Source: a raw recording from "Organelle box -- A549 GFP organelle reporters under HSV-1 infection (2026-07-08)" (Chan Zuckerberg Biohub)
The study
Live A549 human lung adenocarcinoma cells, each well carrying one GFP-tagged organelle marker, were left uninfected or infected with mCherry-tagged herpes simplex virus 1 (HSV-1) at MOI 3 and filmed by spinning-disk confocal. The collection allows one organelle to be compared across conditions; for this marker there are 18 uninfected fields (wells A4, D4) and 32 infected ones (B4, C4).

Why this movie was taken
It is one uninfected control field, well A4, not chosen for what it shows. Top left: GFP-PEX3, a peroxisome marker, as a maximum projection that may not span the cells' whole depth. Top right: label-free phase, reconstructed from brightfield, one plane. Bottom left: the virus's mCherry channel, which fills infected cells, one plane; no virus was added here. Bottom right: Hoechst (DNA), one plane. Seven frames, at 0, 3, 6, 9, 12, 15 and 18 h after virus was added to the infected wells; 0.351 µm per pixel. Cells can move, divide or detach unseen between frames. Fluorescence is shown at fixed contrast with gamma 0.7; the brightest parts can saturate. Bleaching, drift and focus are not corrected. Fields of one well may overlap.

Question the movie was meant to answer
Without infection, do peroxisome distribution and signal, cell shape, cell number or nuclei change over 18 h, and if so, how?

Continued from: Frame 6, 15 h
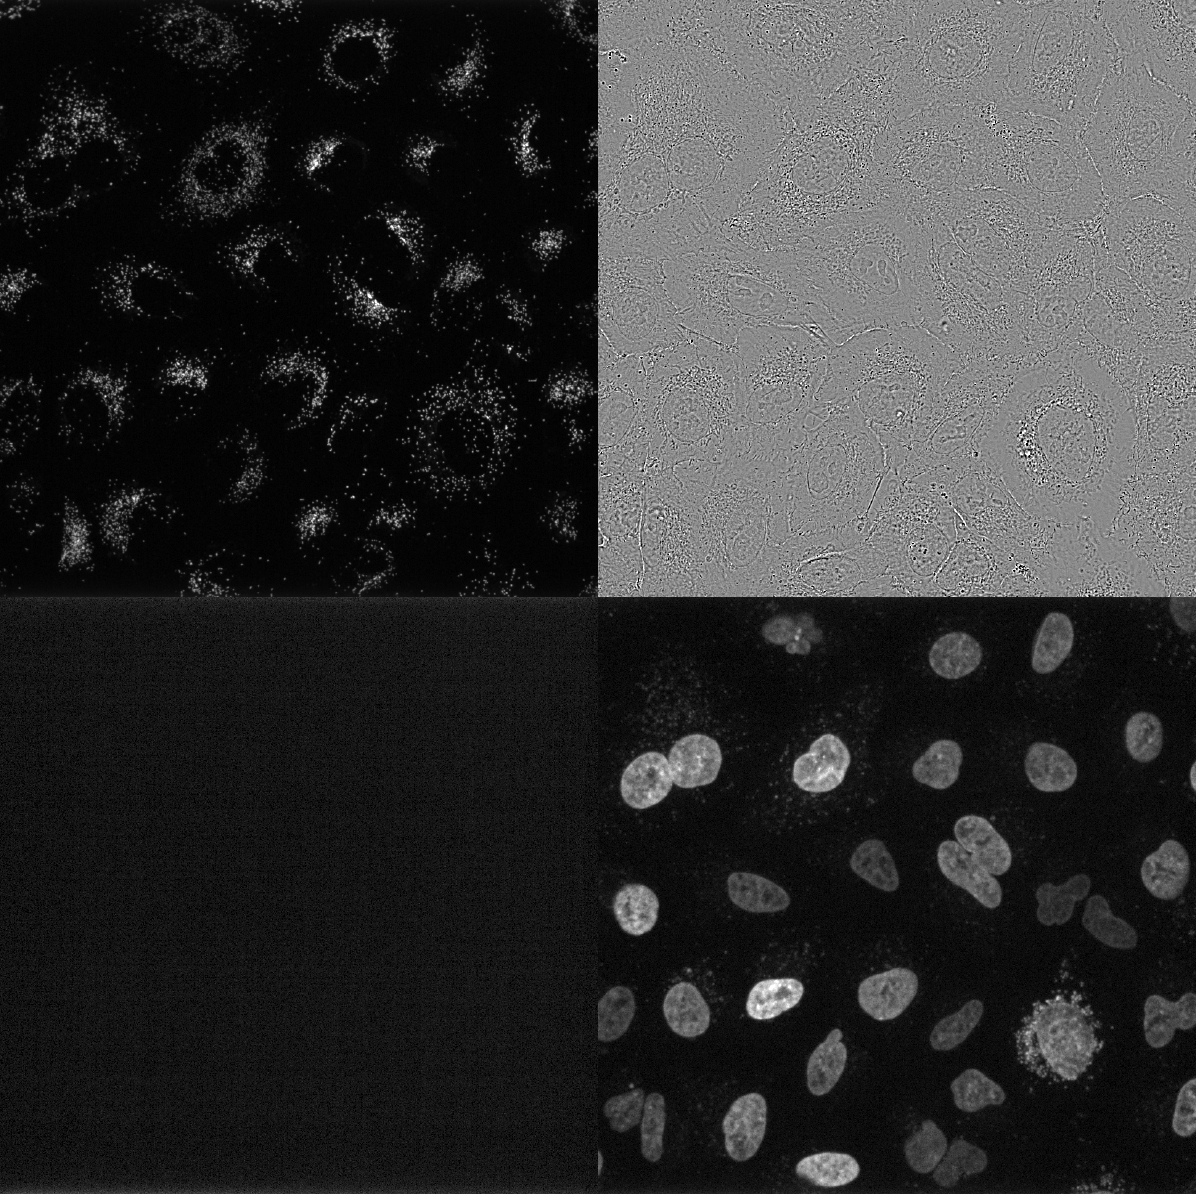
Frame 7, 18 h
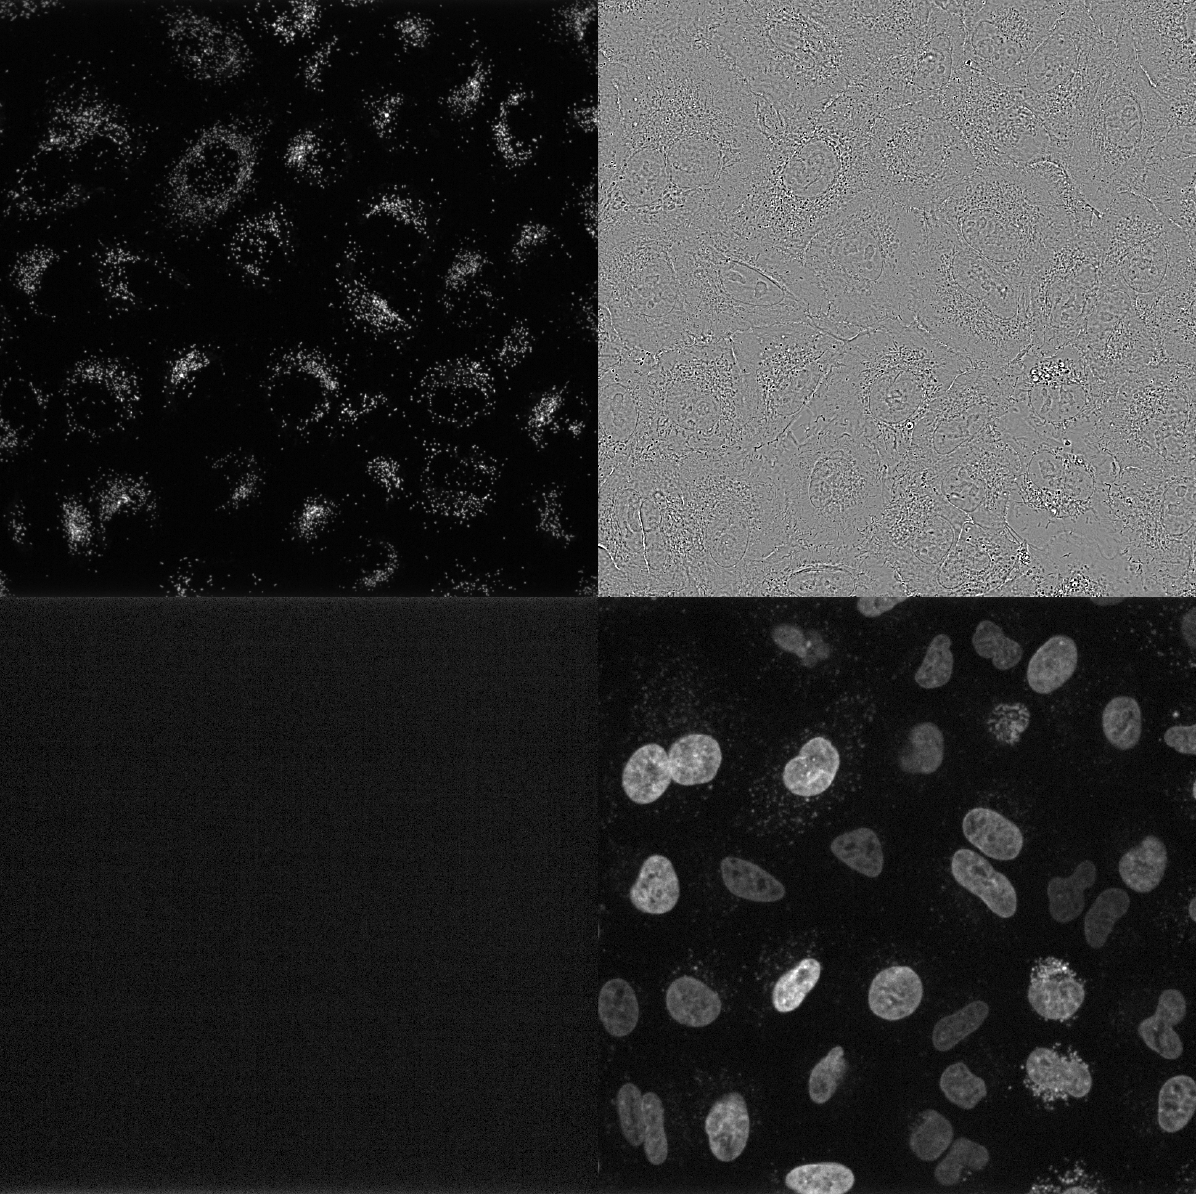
The sheet is proliferating. The large granular cell has almost certainly divided: two smaller nuclei with decondensed chromatin now lie about 25 µm apart where its single large nucleus was. Each is surrounded by PEX3 puncta, Hoechst puncta and coarse phase granules, so both daughters inherited peroxisomes and the probable lysosomes or storage bodies. The other granule-laden cell is still at the bottom edge, so it is not one of this pair. That argues further against chromatin fragmentation. Near the top, one oval nucleus has probably become two, its PEX3 ring replaced by two clusters. A neighbour below has likely entered late prophase or prometaphase, with thread-like chromatin and PEX3 puncta still present.

The binucleate cell, earlier a fast traveller, has barely moved, perhaps because crowding now restrains it. The two crowded central nuclei are separating with their own PEX3 clusters, as expected for two cells.

Over 18 h without virus, peroxisomes shifted repeatedly with migration, spreading and division. Single PEX3 puncta dimmed by about 15–30%, depending on how they are picked, while total signal per nucleus fell only about 10%. Division added cells, lobed nuclei persisted in spread cells, and no virus signal appeared.

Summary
A549 peroxisomes, marked by PEX3, are carried by a cytoplasm that migration, spreading and division keep reshaping. At 0 h the sheet had open gaps, and most cells held their peroxisomes near the nucleus; one elongated cell carried them along both processes. By 9 h that cell had shortened and its peroxisomes had gathered around the nucleus, where they formed a ring by 15 h. Transport probably runs along microtubules, which were not labelled.

A mid-sheet cell was in mitosis at 6 h with its peroxisomes dispersed around the chromosomes, and by 9 h two likely daughters each had some. Open substrate fell steadily, from about 23% of the field at 0 h to 3% at 9 h and none by 15 h. By 18 h the large granular cell and one upper cell had probably divided, and another cell was condensing its chromatin. A binucleate cell moved 26–35 µm per 3 h until 6 h, 12–17 µm until 15 h, then nearly stopped in the confluent sheet.

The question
Largely answered for this field. Peroxisome distribution changes without infection, with cell shape (0, 9, 15 h) and division (6, 9, 18 h). Single PEX3 puncta dim: the median falls about 28% over 18 h, or 15% for isolated puncta, without broadening, so defocus is unlikely. Three other control fields also dim. Bleaching, or less PEX3 per peroxisome, could explain it. Total PEX3 per nucleus stays nearly level here (about 10% lower at 18 h) but falls by a third or so in the other controls, where nuclei multiply faster than total signal. Infected cells must therefore be compared with time-matched controls. Cells become less elongated and the sheet confluent. Visible nuclei rise from roughly 30 to 40, edge nuclei included; division contributes, but so can entry into the field. Most nuclei stay intact, several remain lobed, and median nuclear Hoechst falls by almost half, possibly through bleaching or dye loss. No mCherry signal appears, whereas two infected fields fill with it by 12–18 h. One field sampled every 3 h cannot give rates.

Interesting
1. The granular cell almost certainly divided between 15 and 18 h, and both daughters kept Hoechst-positive granules. A heavy load of lysosomes or storage bodies therefore need not block cycling. I am confident about the division and less so about granule identity: the Hoechst puncta share the granules' cytoplasm and are not peroxisomes, but do not match granules one for one. LysoTracker, LAMP1 staining and a no-Hoechst control would test it.

2. The binucleate cell kept its nuclei touching beside largely shared peroxisomes and did not visibly divide, while several cells with lobed nuclei stayed spread. Past mitotic errors may be tolerated here, and a common microtubule centre could hold the nuclei together. Binucleation is likely, its cause a guess. Membrane, lamin and centrosome labels with longer tracking would test this.

3. Peroxisomes in this field spread out around nuclei: their median spread rose from about 6.7 µm at 0–3 h to 8.6 µm at 15–18 h, and they became less one-sided. Three other controls showed no clear change, and the most crowded kept compact clusters, so crowding alone is a poor explanation. Three cells whose peroxisomes encircled the nucleus (mid-sheet at 3 h, granular and upper at 15 h) were dividing or had probably divided by the next frame, so some rings may mark the approach to mitosis; the once-elongated cell had a ring without dividing. Confidence is low. A cell-cycle reporter with faster imaging, then microtubule perturbation, would test it.

